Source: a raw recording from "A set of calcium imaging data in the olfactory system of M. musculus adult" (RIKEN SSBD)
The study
The authors use in vivo two-photon GCaMP imaging (variant not recorded) in adult mice to record sensory neuron cell bodies, their axon terminals in glomeruli, and mitral/tufted cells. They compare activity during nasal airflow (natural breathing, artificial sniffing or continuous flow) and during odors at several dilutions.

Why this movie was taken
It is one of a series pairing periodic with continuous airflow. Here the label indicates periodic flow, one artificial sniff per 0.6 s, with benzaldehyde 1:1000; the tissue is inferred to be mitral/tufted cell dendrites in glomeruli. Both panels show the same 509 x 24 µm strip, 0.66 µm per pixel. Top: GCaMP fluorescence in gray, brighter when calcium rises. Bottom: dF/F against the mean of 41-46 s, 4 µm blur: black no change, red +30%, yellow +80%, white +150% or more, blue -25%, cyan -50%. The 188 frames, 0.106 s apart, each average 3 scans and cover 41.0-60.8 s of a 315 s recording. Odor times are not recorded; the first of six onsets, about 48 s, is inferred from signals in sampled trials. No breathing trace, and no motion, bleaching or detector-offset correction.

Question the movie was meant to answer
Does calcium signal in the strip change with periodic airflow or around the inferred odor time, and if so where, when and in which direction?

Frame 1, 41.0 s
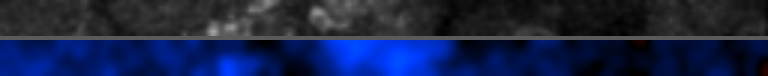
Mitral and tufted cells, the output neurons of the olfactory bulb, each send an apical dendrite into a glomerulus, where it branches into a tuft. There it receives glutamate from the axons of sensory neurons that share one odorant receptor, while periglomerular and short-axon cells shape the input. GCaMP reports calcium entering these processes with synaptic drive and spiking. Other work shows that many sensory neurons also respond to airflow pressure, so sniffing can drive glomeruli rhythmically without odor. Here air is drawn in every 0.6 s, about six frames per cycle, and benzaldehyde should follow near 48 s. The test is whether airflow alone moves calcium, and how odor adds to or suppresses it.

At this moment, before the inferred odor, the tissue is in a low-calcium state. Most of the strip lies slightly under its own 41–46 s average, and one domain about 75 µm wide, the size of a glomerulus, is roughly 20-25% under it, with a smaller low spot among the brightest processes nearby. That domain must therefore spend part of the baseline at higher calcium. This is probably a trough between sniff-driven rises, but slow drift or tissue movement could look the same in one frame. The brighter, knotted processes may be dendrites or somata with more indicator or higher resting calcium.

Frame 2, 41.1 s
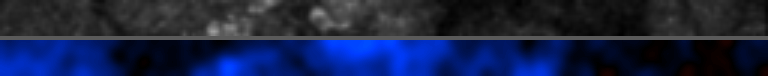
The glomerular processes remain in their low-calcium state, with no clear airflow response across this tenth of a second, about one-sixth of a sniff cycle. The glomerulus-sized domain is still about 20% under its baseline mean, as is the low spot among the bright processes. That persistence argues against single-frame noise and fits a trough lasting at least two frames, though slow drift would fit too.

Around it the changes are small and mixed: the tissue just before the bright processes rises from 10% under baseline to near it, while a domain beyond the low one sinks a little further below, and the curved structure within it dims too. If sniff-driven input reached glomeruli at different times, they could diverge this way, since each pools one receptor type and has its own local inhibition. The tissue shows no sideways displacement, so lateral movement is not the cause, but two frames cannot separate a timing difference from flicker or a small depth shift. Sniff coupling would need the same domains to rise and fall about every six frames.

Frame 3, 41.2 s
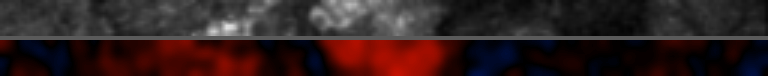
The glomerular processes leave the trough abruptly: the domain that was about 20% under baseline swings to roughly 20% above it within one 0.1 s frame. Its knotted processes brighten in the raw fluorescence too, and the tissue around the other bright cluster rises more weakly. Such a jump rules out slow drift as the main cause and strengthens the sniff reading. A burst of sensory axon glutamate probably depolarizes the tufts sharing this glomerulus together, opening NMDA receptors and voltage-gated calcium channels. No odor is expected yet, so airflow would be the likely drive.

The rise is local: neighboring tissue returns only near baseline, and the strip's far end barely changes, as expected if glomeruli differ in airflow sensitivity. The rising region, about 65 µm wide, lies within the domain that was low. The tissue does not shift sideways, but a small change in depth remains possible, since new bright detail appears there; a repeat about 0.6 s later would favor sniffing but not exclude airflow-locked movement.

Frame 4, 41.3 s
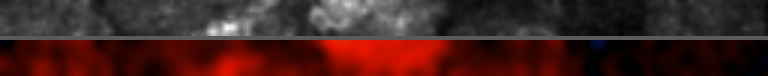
The calcium rise in the main glomerular domain is now slowing and probably nearing its peak: after jumping about 40 percentage points in the last frame, it gains only a few more, to about 25% above baseline. The response spans about 75 µm, the same extent as the earlier low domain. It ends sharply where the bright processes stop, as expected if tufts of one glomerulus share their sensory input.

Weaker activity is now broader. The smaller bright cluster reaches about 30% in one spot, and tissue on both sides that was below baseline moves about 10% above it. These areas may receive weaker or later airflow-driven input, or out-of-focus fluorescence from active neighbors. The far end stays near baseline, which argues against a uniform brightness change. A fall over the next few frames would fit one sniff cycle.

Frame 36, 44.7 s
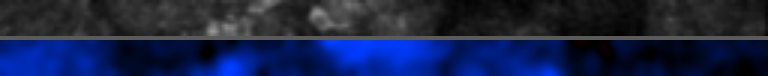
The main glomerular domain has cycled with a steady 0.6 s rhythm: six rises, each to about 23-27% above baseline, separate 41.3 from 44.3 s at near-sniff spacing, with troughs 26-30% below. It peaks at 44.3 s, drops to its lowest level by 44.6 s and is still about 20% under baseline now. That regular repetition before the inferred odor supports airflow-locked drive. Between inhalations sensory input probably wanes, local inhibition limits the tufts, and calcium is pumped out.

The same places that rise also fall: the domain, the small bright cluster and, more weakly, the flanking tissue, while the far end ripples by only a few percent. That repeated map suggests glomeruli with different airflow sensitivity. Tissue at the near end of the strip reaches its turning points about 0.05 s after the main domain, as separate inputs would. The fall reaches halfway in about 0.15-0.2 s, which fast indicators can follow (140 ms half-decay in GCaMP6f mice, PMC4177405), so it does not itself require movement. The processes show no sideways displacement; a sniff-locked shift in depth is not excluded.

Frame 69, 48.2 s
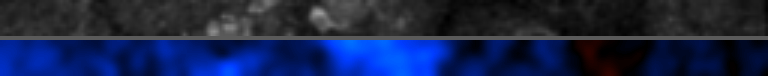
The glomerular processes are still cycling between high and low calcium with airflow, and no odor response has been added by now. The main domain completes six more cycles, each rising to about 24-29% above baseline and falling 26-31% below it. It stands near 29% at 47.9 s, falls through baseline by 48.1 s and is now about 26% below. This trough comes 3.6 s after the one at 44.6 s, six sniffs, and is no deeper than the others. The same domain and small bright cluster lead the swing, while the far end moves by only a few percent, so the map of airflow sensitivity is stable.

Nothing hints at early suppression. Odor may not have arrived, or may not yet have reached the receptors in effective amounts. In a companion recording of the same strip with continuous airflow, this baseline rhythm is absent, so it depends on pulsed flow. Pulsed pressure could still move tissue slightly in depth, but the curved structure beyond the domain keeps about the same contrast against its surroundings in the troughs at 44.7 s and now, giving no sign of a focus change.

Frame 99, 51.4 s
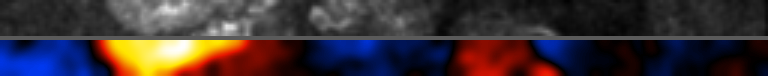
Odor-like excitation has swept the glomeruli and is now narrowing to a few. From 48.8 s calcium rises first in the strongest domain, its flanking tissue and a third domain beyond the airflow domain, then 0.1-0.2 s later in the airflow domain, a patch beyond the third domain and the far end. Two bursts follow, near 49.1 and 49.7 s, about one sniff apart. The strongest domain, flank and patch reach 140% or more, the third domain about 120%, the airflow domain about 75% then 50%, and the far end about 90% in the first burst only. Benzaldehyde probably drove many receptor types together; the staggered onsets argue against a flash of light.

Activity then diverges. The flank falls to about 15% below baseline, and the airflow domain misses its next rise and sinks to 41% below at 50.7 s, with its latest trough still 35% below. Inhibition by periglomerular or short-axon cells, or a post-excitation undershoot, would fit. The strongest domain stays excited, pulsing at 50.5 and 51.2 s, when the airflow domain is low. That half-cycle offset suggests odor input arriving at a different sniff phase. The third domain decays stepwise from about 60% at 50.5 s to 10-15% now.

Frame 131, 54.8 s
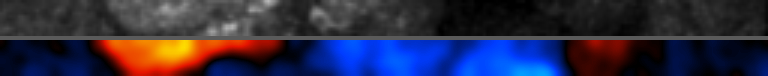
The odor-like response is waning, and the glomeruli are recovering at different rates. The strongest domain held about 75-120% above baseline until 53.7 s, pulsing with each sniff, then stepped down to about 35-55% over the last sniff. Ending odor, sensory adaptation or presynaptic inhibition of the axon terminals could each explain this, and the odor's end is not recorded. The third domain crossed baseline at 51.5 s and has stayed about 25% below it since 52.5 s. Such sustained suppression fits lingering inhibition by periglomerular or short-axon cells, or a post-excitation undershoot. Its curved structure dims along with the rest of the domain, and the same suppression occurs in the companion continuous-flow recording, so a chance focus change is unlikely.

The airflow domain regains its rhythm gradually: successive peaks climb from about 5% at 51.5 s to 10, 15, 20 and finally 26% at 54.5 s, while troughs return from 34% to about 25% below baseline. Odor-linked inhibition or reduced input therefore faded over about 3 s. The strong domain's pulses peak when the airflow domain is low, consistent with different sniff timing and hard to explain by one shared movement. The flank is no longer steadily low.

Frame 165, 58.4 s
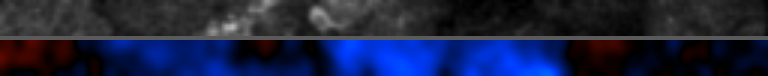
The odor-like excitation has died away sniff by sniff, leaving the glomerular circuit dominated by its airflow rhythm. The tufts of the strongest domain gave pulses of about 54, 36, 17 and 9% between 54.9 and 56.8 s, then reached baseline near 57 s, and now stay between baseline and about 10% below it. Sensory drive probably faded over several sniffs while calcium was cleared, with slight residual inhibition possible. Its last clear pulses still peaked near the airflow domain's troughs, so odor and airflow input kept different sniff phases. The other formerly excited domain remains about 10-20% low, compared with about 25% through 56 s, as expected if lingering inhibition is fading.

The airflow domain still falls from about 30% above baseline at 58.1 s to about 20% below now, so its drive outlasts the odor-like response. Tissue flanking the strongest domain averages about 20%, locally 30%, near 58.2-58.3 s, while the airflow domain is already falling. That lag of roughly 0.08 s suggests another glomerulus with later sniff-driven input and argues against a uniform brightness change, though airflow-locked tissue movement in depth remains possible.

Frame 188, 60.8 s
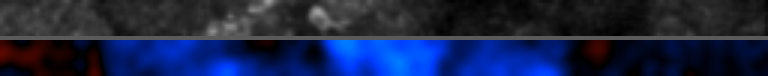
The glomerular circuit is now running mainly on airflow again. The airflow domain's tufts fall from about 26% above baseline at 60.5 s to about 27% below it now, 2.4 s or four sniffs after the trough at 58.4 s, with the same amplitude as before the odor. The strongest odor-like domain shows no renewed excitation and cycles weakly from just under baseline to about 15% below it, again nearly in step with the airflow domain. Its benzaldehyde drive has probably ended, with slight inhibition remaining; bleaching is a weaker explanation, because the far end averages its baseline level.

The other formerly excited domain is recovering: it comes close to baseline at the airflow peak and dips only about 16% at the trough, instead of staying about 25% low as at 54.8 s. That favors fading inhibition over a permanent focus change.

The flanking tissue again lags, staying about 10% above baseline at 60.7 s when the airflow domain is already below it, which supports later sniff-driven input. Overall, airflow modulates particular glomeruli most strongly, while the odor briefly excited nearly all of them and then left excitation in some and suppression in others. Airflow-locked movement in depth cannot be fully excluded.

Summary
Mitral and tufted cell tufts (inferred tissue) receive sensory axon glutamate in glomeruli, where local interneurons limit it, and GCaMP reports the resulting calcium. From 41.0 s, one glomerulus-sized domain about 75 µm wide cycled every 0.6 s between about 28% below and 26% above baseline. Probably each inhalation drove airflow-sensitive axons.

From 48.8 s almost the whole strip was excited in two bursts, near 49.1 and 49.7 s: the strongest domain and its flank beyond 140%, a third domain about 120%, the airflow domain about 75% then 50%, and even the far end about 90% once. The strongest domain then stayed mostly 75-130% above baseline with sniff-rate pulses until about 54 s and declined stepwise to baseline near 57 s. The third domain decayed, crossed baseline at 51.5 s, stayed about 25% below and was recovering by 60.8 s. The airflow domain missed one rise, sank to 41% below at 50.7 s, and regained full peaks by 54.5 s. This fits benzaldehyde drive followed by inhibition that differed between glomeruli.

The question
Yes, in this trial. Calcium changes with a 0.6 s airflow rhythm, strongly in the airflow domain (amplitude about 28%), at 9-17% in most other tissue, and only a few percent at the far end. A companion recording of the same strip under continuous airflow lacks it (about 1%), so it depends on pulsed flow. Because pulsed pressure could also move tissue, that alone does not prove calcium, but sideways movement is below 0.1 µm and domains differ in timing. A shift in depth remains possible.

Around the inferred odor time, the signal rises everywhere from 48.8 s, then goes up in the strongest domain and down in the airflow and third domains. The same onset, two bursts and suppression occur under continuous airflow, so they do not require sniff pulses. Odor as the cause is likely but not proven, because odor times are unrecorded and only one presentation is shown in each recording.

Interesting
1. The strongest domain follows airflow in step with the airflow domain before the odor, but its pulses from 50.5 to about 56 s peak in that domain's troughs. Odor input may arrive later in each sniff than mechanical input, or inhibition may alternate between the glomeruli. I am confident of the shift, not its cause. Recording breathing and axon terminals with the tufts, at several dilutions, would test this.

2. The third and airflow domains switch from excitation to several seconds of reduced calcium. Periglomerular or short-axon inhibition could outlast the sensory drive; other work finds that suppression in mitral/tufted glomeruli grows with overall excitation (PMC11908152). Confidence in the suppression is fairly high, since it recurs under continuous airflow. A depolarization undershoot is an alternative, and GABA receptor blockade would test it.

3. Two brief bursts reach nearly all tissue, yet only the strongest domain stays excited for five seconds or more. Under continuous airflow its later response is a smooth plateau that ends by about 54 s, so the sniff pulses shape it and may prolong it. A sensitive receptor responding to lingering odor could explain this, as could slow glomerular excitation. Confidence in the cause is low. Measuring the odor at the nostril while imaging axon terminals would separate these.

